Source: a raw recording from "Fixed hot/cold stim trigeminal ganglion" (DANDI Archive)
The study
Larval zebrafish are imaged by two-photon microscopy while flowing water is warmed and cooled in a fixed sequence, to ask how neurons respond to hot and cold. The trigeminal ganglion holds the head's somatosensory neurons.

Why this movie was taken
It is one of several planes (index 5) from fish 83, 6 days old, nac -/-, Elavl3-H2B:GCaMP6s, each with its own run; it was not chosen for its content and may be uneventful. GCaMP in neuronal nuclei brightens as calcium rises. Single grey panel, aimed at the trigeminal ganglion; neighbouring brain and ganglia may be included and nothing is labelled. 0-1073 s, 198 frames, 13 raw frames (5.4 s) averaged each, 0.434 µm pixels, smoothed, fixed contrast. No motion or bleaching correction; sideways or depth shifts can mimic activity. A second label ("vglut" in the file name) is unconfirmed. Water: 24.6 °C at 0 s, 18.5 at 77 s, 25.3 at 115 s, 24.1 at 136 s, 30.8 at 174 s, 28.8 at 195 s, 34.0 at 226 s, 31.9 at 319 s, 18.2 at 413 s, 17.7 at 497 s, 24.8 at 542 s, 25.4 at 626 s, 32.4 at 662 s, 32.2 at 734 s, 25.5 at 807 s, 24.1 at 868 s, 18.1 at 922 s, 17.7 at 970 s, 28.8 at 1021 s, 25.4 at 1051 s, 32.1 at 1073 s.

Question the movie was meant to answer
Does nuclear fluorescence in this plane change with water temperature, and if so where and when?

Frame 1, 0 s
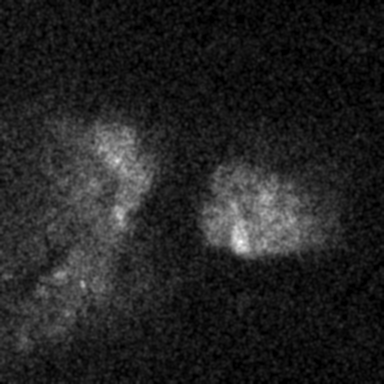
The larva's head holds two populations of neurons in this plane: a compact cluster, probably the trigeminal ganglion, and across a dark gap an elongated, fainter band that is probably the edge of the brain. Neither is labelled, so the compact cluster could be another cranial ganglion.

Trigeminal neurons send one branch into the skin of the head and another into the hindbrain. In other work, heat or cold opens temperature-gated channels, including TRP channels, in the skin endings; the resulting spikes open voltage-gated calcium channels at the soma, and calcium spreads into the nucleus. There it binds H2B-tethered GCaMP6s, which reports firing with a lag of seconds. Warming and cooling the water will test whether particular cells follow absolute temperature, its rate of change, or neither.

At 24.6 °C, before the first cooling, most of the cluster has modest, diffuse fluorescence, while one elongated spot at its margin is much brighter, and a few small bright spots lie in the band. These cells may have high resting calcium or spontaneous activity, but strong reporter expression or a favourable depth would look the same. One frame cannot separate these, and individual nuclei are poorly resolved, so this is only the baseline for what follows.

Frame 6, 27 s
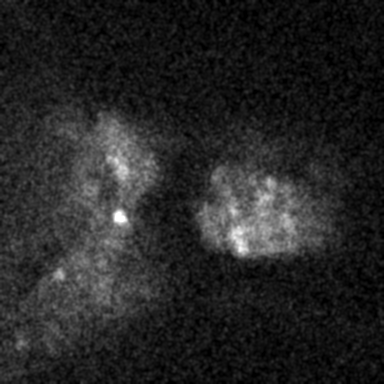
The plane itself is probably settling to a slightly different depth, so the first strong brightening cannot yet be credited to a neuron responding. A compact spot at the narrow waist of the elongated band, already faintly visible, climbs within about 10 s and then stays bright, near the top of the display range. Sustained firing could load a nucleus with calcium this way, since H2B-GCaMP6s integrates slowly.

Over much the same seconds, however, the lower band gains about 30% and the ganglion-like cluster nearly 10%. The band's outline changes, one small spot farther along it disappears while its neighbour brightens, and the cluster turns from diffuse to grainier. Such simultaneous changes in both tissues fit a new optical slice, which could bring a strongly labelled nucleus into focus.

The cluster's bright marginal cell or cells persist with little rise, and no group of nuclei inside it stands out from this general gain. The water has cooled only from 24.6 to 23.9 °C, a weak stimulus for so strong a change. If the spot later follows the temperature steps while its neighbours hold still, activity becomes the better explanation.

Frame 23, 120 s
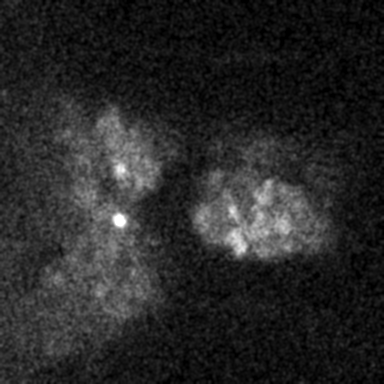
Cooling probably drives a few neurons outside the ganglion-like cluster, whereas the waist cell's dip looks more like a focus change. From about 49 s (21.6 °C) a cell deeper in the brain, medial to the waist, emerges; its signal more than doubles by 71-76 s as the water reaches 18.5 °C and is gone by 87 s, after rewarming has begun. The band's outer corner and the faint tissue just outside the cluster brighten by roughly half over the same cooling and fade by about 93 s. The band holds its form until about 71 s, so cooling-evoked calcium entry explains these rises better than refocusing, though their fall overlaps a depth change and one cooling cannot exclude spontaneous firing.

The waist cell stays bright through the cooling, is only slightly weaker at 76 s, reaches its lowest at 87 s with the water already back near 21 °C, and recovers by 104 s. A tonically active neuron silenced by cold should have dimmed earlier. At the dip a small spot farther along the band brightens, and by 120 s the band has changed outline while the cluster shows new patches. Both tissues are probably being sliced differently, perhaps because temperature moves the preparation.

No group within the cluster brightens during cooling, and its marginal cells stay bright. Repeated coolings would test the responding cells.

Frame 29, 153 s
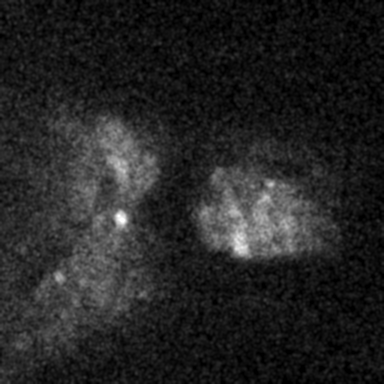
The preparation probably shifts depth again as warming begins, which fits the reading of the waist cell's first dip as movement. From 120 to 142 s, with the water near 24-25 °C, that cell stays near the top of the display range and the band and cluster keep roughly the same form. It then dims slightly by 153 s, as the water climbs from 24.1 °C at 136 s toward 30.8 °C at 174 s.

As it fades, a small spot farther along the band emerges; during the 87 s dip it was a still farther one that brightened. The band narrows, its upper bright cell blurs into a streak, and the cluster's internal pattern changes. Nuclei at different depths would trade places this way.

The earlier minimum also fell between the 18.5 and 25.3 °C readings, so suppression by warming remains possible. The ganglion-like cluster shows no coordinated brightening and its marginal cells persist, so no heat response is evident yet.

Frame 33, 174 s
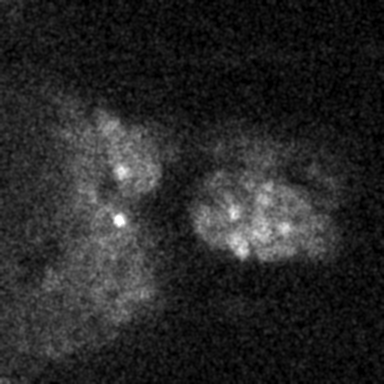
The preparation is probably drifting back through depth while the water warms toward 30.8 °C, and the two spots that appear inside the ganglion-like cluster are most likely refocused nuclei. The waist cell stays dimmer through 158 s, then recovers by 163 s and remains bright. Simple suppression by warmth, left open at 153 s, therefore looks less likely, although a brief inhibition at warming onset could still recover this way.

The small spot farther along the band fades by 169 s, reversing the earlier exchange, and the band's upper streak resolves into a rounded, nucleus-like spot. Within the cluster, two interior spots emerge from 163 s and are clear by 174 s, while the marginal cells stay bright. Heat-driven firing could fill these nuclei with calcium over such seconds. But both also stood out near 120-130 s, when the water was only 24-25 °C and the band had the same form. Their visibility therefore follows the slice rather than temperature, and they are weak candidates for heat-responsive cells.

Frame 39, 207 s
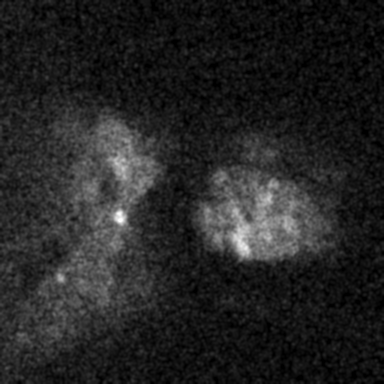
The preparation probably shifts depth again as the water rewarms from 28.8 °C at 195 s toward 34.0 °C at 226 s. The waist cell stays bright to about 202 s and dims by 207 s, while the small spot farther along the band reappears at 202 s and the band narrows. Similar exchanges came near 87 and 153 s, also on warming ramps, so the movement now looks locked to warming. A warmth-activated cell paired with a briefly inhibited one could mimic this, but would not reshape the band.

The two interior spots of the ganglion-like cluster persist to about 191 s, then blur by 207 s as warming resumes. This weakens them further as heat-responsive cells, while the marginal cells stay bright.

A cell just outside the cluster is the better sign of activity, and it may respond to cooling even in warm water. It brightens from 185 s, peaks near 191 s and fades by 207 s, within the dip from 30.8 to 28.8 °C, and the same site brightened during the first cooling at 65-76 s. Its signal roughly doubles while the band holds steady, so a calcium transient is likelier than refocusing there, although its fading overlaps the new shift.

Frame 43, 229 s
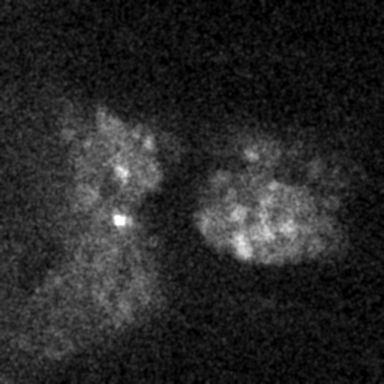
One interior cell of the ganglion-like cluster probably fires as the water warms toward 34.0 °C, the best candidate so far for a calcium response to heat. Its nucleus about doubles in brightness between 207 and 212 s, stays bright at 218 s, dims by 223 s and no longer stands out at 229 s. A second cell nearer the cluster's far tip brightens with it at 212 s, and the marginal cells gain only slightly. The band changes little during the rise, so a focus shift explains the onset less well than it did for earlier spots.

Spikes driven by heat-sensitive skin endings could load the nuclei this way, and the fading near peak temperature would suggest sensitivity to warming rate or adaptation. But the fading overlaps another depth change: the small spot farther along the band disappears, the waist cell brightens and the band broadens. A new spot just outside the cluster at 229 s may therefore also be a refocused nucleus. One event cannot exclude spontaneous firing or touch input from a struggle; repetition on later warming would strengthen the case.

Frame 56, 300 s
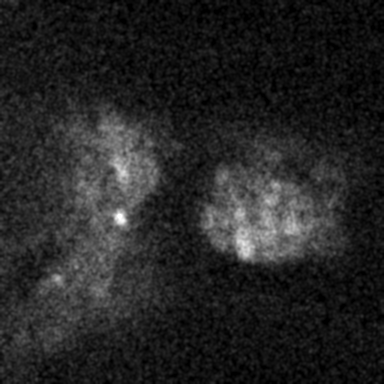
The interior cell of the ganglion-like cluster that flared near 212 s fires again in hot water, which strengthens it as a heat-sensitive neuron. At 267 s, with the water at 32.3 °C, the same nucleus nearly doubles in brightness for about 5 s, and it rises weakly once more at 278 s. The second cell nearer the far tip joins it at 267 s while the band does not change, so refocusing is a poor explanation. These repeats come while temperature falls slowly from 34.0 °C, so absolute heat suits them better than warming rate. Brief synchronous firing could also follow a struggle that stimulates touch endings. No sustained group response appears, and the marginal cells stay bright.

Just outside the cluster, a cell brightens to a clear peak at 272 s and then fades. Slow cooling from the 34 °C peak could drive it, although drift begins to overlap.

The slower change is probably another drift in depth. From about 261 s the far part of the band narrows and its small spot returns by 278 s, while the waist cell stays bright and looks only slightly weaker by 300 s. This corrects the 207 s note: the shift is not confined to warming ramps, although delayed thermal movement of the preparation could still drive it.

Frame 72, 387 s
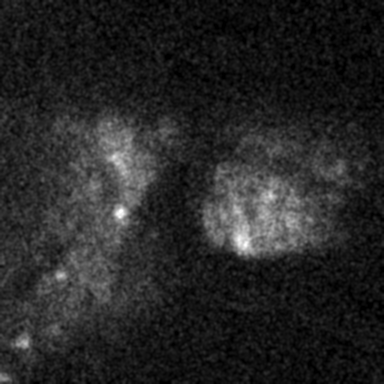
Cells just outside the ganglion-like cluster probably fire as the water falls from 31.9 °C at 319 s toward 18.2 °C at 413 s, while the preparation also moves. One spot emerges there from 343 s and is clearest near 359 s; a broader group, toward the cluster's far end, then brightens through 387 s. The slice now resembles those near 87-93 and 153-158 s, when this tissue was faint during warming, yet its signal is about twice as strong. Depth alone therefore does not explain it, and spiking evoked by cooling is the likelier source. The outer corner of the band brightens with it, as in the first cooling.

Other changes fit movement. The waist cell holds steady to about 343 s, then weakens by 370 s and partly recovers by 387 s. The band's small spot strengthens from 359 s, a second, farther nucleus-like spot is clear by 370 s, and a third shows at the field's edge by 387 s. The band also narrows, and by 387 s both tissues have shifted slightly in the same direction.

The ganglion-like cluster itself shows no coordinated brightening. Its marginal cells stay bright and merge with a streak reaching inward, probably a neighbouring cell or layer coming into focus. Holding at 18 °C should show whether the outer cells adapt.

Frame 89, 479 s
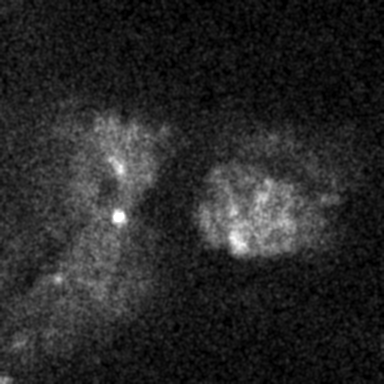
Cells just outside the ganglion-like cluster reach their strongest signal as cooling ends, then mostly adapt, which is the clearest cold response so far. Two or three nuclei stand out at 403-419 s, with the surrounding tissue about twice as bright as in similar slices at mild temperature. Most fade by 447 s while the water stays near 18 °C, as neurons sensitive to falling temperature would. At least one far nucleus declines more slowly and is still above its earlier level at 479 s, suggesting a sustained component. The fading overlaps a slow change of slice, so some of it may be focus. The band's outer corner also stays bright until about 463 s.

The waist cell is not held silent by cold. It dims to a low around 400-420 s, much less deeply than near 87 s, then brightens steadily from 436 s and is near the top of the display range by 479 s, with the water still near 18 °C. Slow drift in depth is likelier than inhibition followed by adaptation, because the band's small spots weaken over the same period and its upper streak sharpens.

Within the cluster, the marginal cells stay bright and no group brightens together.

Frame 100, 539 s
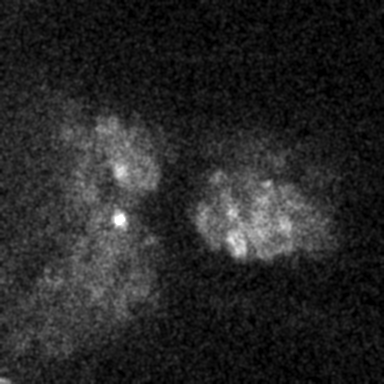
The slice holds fairly steady through the cold and probably shifts depth again as the water rewarms, so the stable stretch is the more informative part. From 479 to about 517 s, with the water still 17.7 °C at 497 s, the waist cell stays near the top of the display range, the band keeps its form and no group of cells in the ganglion-like cluster brightens. Prolonged cold therefore neither silences the waist cell nor visibly drives a sustained cluster response in this plane, though dim or adapted cells could be missed.

By 528-539 s, approaching 24.8 °C at 542 s, the band's small spot fades, its upper streak rounds into a nucleus-like spot, and the cluster extends outward with a more clumped interior. Both tissues reshape together, as around 174 s, which favours refocusing over rewarming-evoked firing. The waist cell barely changes, so its dimming is not a fixed consequence of warming. A faint spot near it at 539 s is too brief to interpret.

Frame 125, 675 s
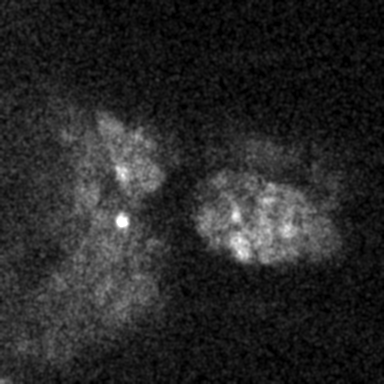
The heat-sensitive candidate in the ganglion-like cluster fires again as the water completes its warming from 25.4 °C at 626 s to 32.4 °C at 662 s. The mid-cluster cell that flared near 212 and 267 s brightens by about half at 665 s and is back to its resting level by 670 s, although the cluster shows no sustained group response. It stayed quiet throughout the 25 °C hold, including slices with the same band form, so heat above about 32 °C is the better predictor of its firing than depth.

Another interior cell, next to the bright marginal cells, brightens between 654 and 675 s, but its nucleus was also distinct at 539-583 s, near 25 °C, before blurring from 610 s. The band's upper streak rounds into a nucleus-like spot and the whole cluster turns grainier as it reappears, so a return toward the earlier optical slice is likelier for this cell.

The waist cell stays near the top of the display range, slightly weaker at 643-654 s, so neither 25 °C nor this warming clearly silences it, although saturation could hide a rise. The faint spot near it was not as brief as noted at 539 s: it persists to 583 s and fades by 610 s at nearly constant temperature, which points to slow drift or to activity unrelated to the stimulus.

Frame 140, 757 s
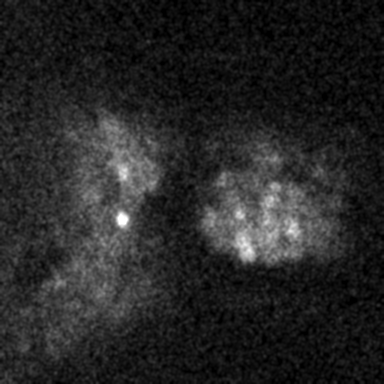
The mid-cluster cell that flared at 212, 267 and 665 s fires repeatedly during the 32 °C plateau (32.4 °C at 662 s, 32.2 °C at 734 s), so its activity now looks tied to hot water. Its nucleus nearly doubles in brightness at 703-708 s, is almost back to rest by 714 s, and rises by half again at 725 s. Short bursts could do this; the fall within about 5 s is quick for H2B-GCaMP6s, so each is probably brief. At 703 s several other cluster nuclei and the marginal cells brighten with it, while most of the band does not, which argues for a brief shared input to the ganglion rather than refocusing. Hot water acting on skin endings could provide it, as could a struggle that stimulates touch endings; body movement is not recorded here.

The interior cell beside the marginal cells blurs and re-sharpens without a lasting rise, which weakens a tonic heat response there. The waist cell stays near the top of the display range throughout. By 757 s, with the water cooling toward 25.5 °C at 807 s, the band's upper lobe dims, its small spot faintly returns and the cluster looks patchier, consistent with renewed depth drift.

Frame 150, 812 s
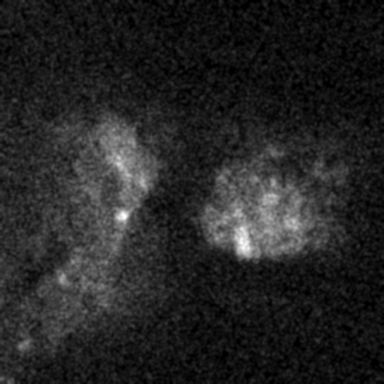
The preparation is probably moving in depth again as the water cools from 32.2 °C at 734 s to 25.5 °C at 807 s, and no clear cooling response emerges in the ganglion-like cluster. The waist cell stays near the top of the display range to 768 s, then weakens from 773 s and is clearly dimmer by 812 s. Meanwhile the band narrows, its small spot strengthens by 801 s, and two farther nucleus-like spots are visible by 812 s.

This resembles the sequence at 343-387 s, so it now looks tied to cooling from about 32 °C and does not require cold water. Neurons sensitive to falling temperature, alongside an inhibited waist cell, could repeat this way, but both tissues again shift slightly in the same direction, which favours thermal movement.

Within the cluster, the interior cell beside the marginal cells loses definition while the marginal cells stay bright. Lost heat-driven firing could do this, but it showed no lasting rise on the plateau, so refocusing is likelier.

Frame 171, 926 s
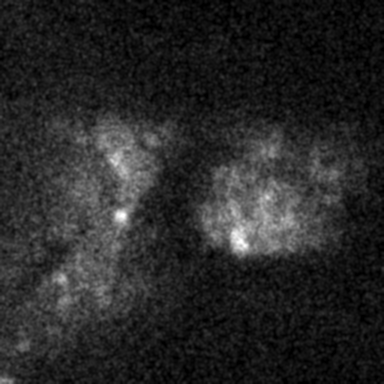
The cells just outside the ganglion-like cluster brighten again with falling temperature, and firing evoked by cooling is now likelier than tissue movement. While the water settles from 25.5 °C at 807 s to 24.1 °C at 868 s, these cells and the far spots of the band fade and the waist cell regains brightness, undoing the previous shift. From about 899 s, on the way to 18.1 °C at 922 s, the outer cells re-emerge, and they are clearer at 926 s. Their signal is then about 70% higher than in similar slices at mild temperature. The same tissue brightened toward 76 s and was clearest at 403-419 s, so the response now recurs at all three main coolings. The brain cell medial to the waist that appeared in the first cooling also returns at 893-910 s.

Some movement continues: the far band spots also return by 904 s, and the upper band changes form by 926 s, partly because its outer corner brightens. Drift is thus not specific to cooling from about 32 °C.

One mid-cluster nucleus sharpens at 888-904 s and then weakens. A brief burst could do this, but a spot lay near the same site at 812-828 s, so refocusing may explain it. The marginal cells stay bright, and no group within the cluster brightens together.

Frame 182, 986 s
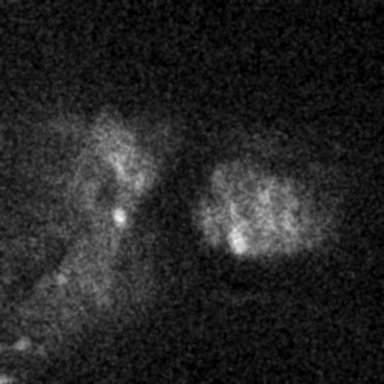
The cells just outside the ganglion-like cluster lose signal gradually while the water stays cold (18.1 °C at 922 s, 17.7 °C at 970 s) and then quickly as it rewarms, as adapting cooling-sensitive neurons would. Their patches weaken from 937 s, one nucleus-like spot lingers to 964 s, and almost nothing is left by 986 s. About a third of the signal is gone by 970 s and most of the rest goes within the next 16 s, as the water warms from 17.7 °C to about 22 °C. A similar slow fade followed cooling at 419-447 s. The diffuse tissue around the spots fades with them, so a slow change of slice may contribute.

The waist cell stays bright from 926 to 975 s, unlike its low around 400-420 s just after a similar cold reading, which further weakens inhibition by cooling. Between 975 and 986 s it dims, the upper band narrows around a dark gap and a far band spot brightens. This probably marks another depth shift as warming toward 28.8 °C begins, as in the earlier warmings.

Within the cluster, a mid-cluster nucleus sharpens at 975 s and blurs by 986 s, too briefly to separate firing from focus, and no group brightens together.

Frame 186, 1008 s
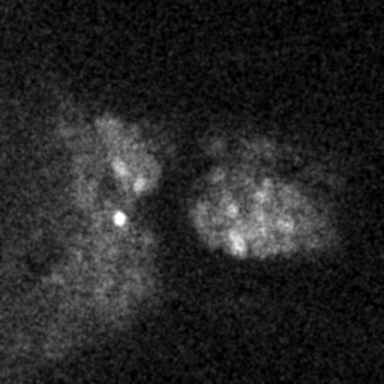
The preparation probably passes back through depth as the water warms from 17.7 °C at 970 s toward 28.8 °C at 1021 s, so the several nuclei that emerge in the ganglion-like cluster are only weak candidates for heat-driven firing. Three or more interior cells become distinct, mostly between 1002 and 1008 s. Warming-evoked calcium entry could fill them together on this timescale. But the band's far spots fade over 997-1008 s, its upper streak resolves into two nucleus-like spots and the waist cell climbs to the top of the display range by 1002 s. Similar joint sharpening came near 120, 174 and 539 s, two of them at about 25 °C, which fits thermal movement, though a repeatable neural response could ride on it.

Patches just outside the cluster reappear by 1008 s, but on the side nearer the band. The far outer cells that brightened with cooling stay at their resting level, so this return does not weaken their selectivity for cooling. The new patches may be refocused nuclei or cells that respond to warming. The marginal cells stay bright without a clear rise, and the mid-cluster cell that fires near 32 °C is silent here.

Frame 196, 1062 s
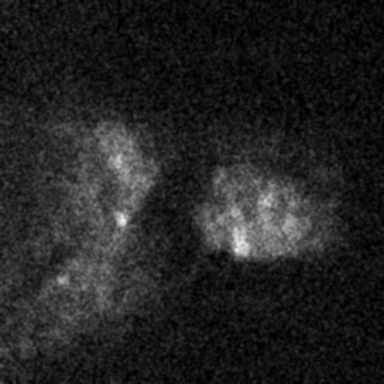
The preparation probably shifts depth once more as the water rewarms from 25.4 °C at 1051 s toward 32.1 °C at 1073 s. The waist cell stays near the top of the display range from 1008 to 1051 s, through both the 28.8 °C reading and the cooling after it, then dims sharply by 1062 s. Over that last step the band narrows, its small far spot returns, its upper nucleus blurs and the patches outside the ganglion-like cluster fade. The same exchange came during warming near 153 and 207 s, so warming-linked movement explains it better than inhibition of one cell.

The interior cluster nuclei that emerged at 1008 s remain visible through most of the cooling, and the one beside the marginal cells softens only by 1051 s. Slow nuclear calcium decay could outlast a heat response, but a steadier slice would also keep them visible. A faint spot at the band's margin at 1019-1035 s is too weak to interpret. No group in the cluster brightens together.

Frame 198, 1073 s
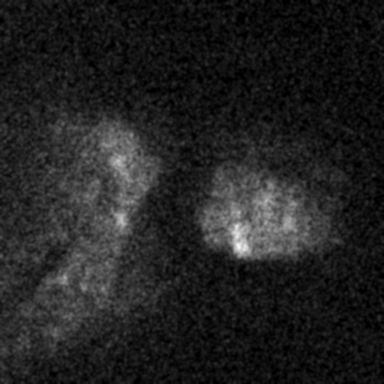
The ganglion-like cluster shows no coordinated response as the water reaches 32.1 °C. Its interior nuclei lose definition between 1062 and 1073 s, while the marginal cells stay bright. The mid-cluster cell that fires in hot water stays silent, but the water has only just become hot, and a response lagging by seconds could fall after the recording ends.

The preparation probably keeps shifting in depth. The waist cell fades further from 1062 to 1073 s and the band's small far spot weakens with it, while the cluster and band as a whole dim slightly and the lower band's edge becomes more defined. The two spots therefore do not always trade places, as they seemed to at 1062 s. Shared inhibition by warming could dim both, but would not reshape the band.

Across the movie, much of the change around temperature ramps comes together with tissue form, yet two responses stand out from it. The mid-cluster cell flared at 212-223, 267, 278, 665, 703-708 and 725 s, always with the water above 32 °C and never below. Cells just outside the cluster brightened toward the end of each main cooling. Motion-corrected traces and repeated trials would still be needed to separate a direct thermal response from movement of the tissue or of the larva.

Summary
Trigeminal neurons sense water temperature through endings in the head skin. In other work, temperature-gated channels there drive spikes, calcium enters the soma and spreads to the nucleus, and H2B-GCaMP6s reports it with a lag of seconds. This plane shows a compact cluster, probably the trigeminal ganglion, and a fainter band, probably the brain edge. Fainter cells beside the cluster belong to a second cell group that is plain in other planes of this fish; the trigeminal and anterior lateral line ganglia lie close together here [PMC10423815], so which is which is unconfirmed.

One mid-cluster cell flared briefly at 212-223, 267, 278, 665, 703-708 and 725 s, always above 32 °C. Cells outside the cluster, and the band's outer corner, brightened toward the end of each main cooling (near 76, 414 and 926 s) and faded in sustained cold or on rewarming. The cluster's marginal cells stayed bright throughout. The waist cell rose within about 10 s, dimmed near 87, 153, 212, around 400-420, 812 and 986 s and from 1062 s, and otherwise stayed bright, in cold as in heat. These dips came with reshaping of both tissues, mostly at warming onsets, so the preparation probably moved through depth in step with temperature. Two other planes, recorded in separate runs, changed with nearly the same time course.

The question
Yes, in part. Nuclear fluorescence changes with temperature in two places where depth alone is a poor explanation. In the compact cluster, the mid-cluster cell's flares fell in 9 of the 34 averaged frames at or above 32 °C and in none of the other 164, while frames with matching tissue form lacked them. Just outside the cluster, signal at the ends of the second and third coolings was about 1.7-1.8 times that in similar slices at mild temperature. Elsewhere, including the waist cell and the interior nuclei that appear near 120, 174, 539 and 1008 s, changes follow the slice, and a neural cause is not shown. The slice at 1073 s (32.1 °C) resembles that at 0 s (24.6 °C). No sustained response of the whole cluster was visible.

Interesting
1. The mid-cluster cell fires in short bursts only in hot water, with other cluster nuclei joining at 212, 267 and 703 s. In another plane of this fish, run separately, cells at the cluster's far tip brightened by 33-75% at nearly the same times (212, 278, 665, 708 and 725 s) while the brain did not. Confidence that this is neural is fairly high; the cause is open, because hot water may excite the endings directly or provoke struggles that stimulate touch endings. Filming the tail, paralysing the larva, and testing TRPV1 or TRPA1 mutants would discriminate.

2. The cells outside the cluster behave like cooling-sensitive neurons that partly adapt, and at least one stays active longer in the cold. Similar cells fire during cooling in two other planes. Confidence is moderate to high for a cooling response and low for which ganglion they belong to. Anatomical markers and steps of different cooling rate would test this.

3. A brain cell medial to the waist lit up between 49 and 82 s in the first cooling and more weakly near 893-910 and 932 s in the last. It could receive the cold signal from the ganglia. Confidence is moderate, because the first rise came in a steady slice but later ones were brief. Volumetric imaging with a calcium-insensitive nuclear label would separate firing from focus.

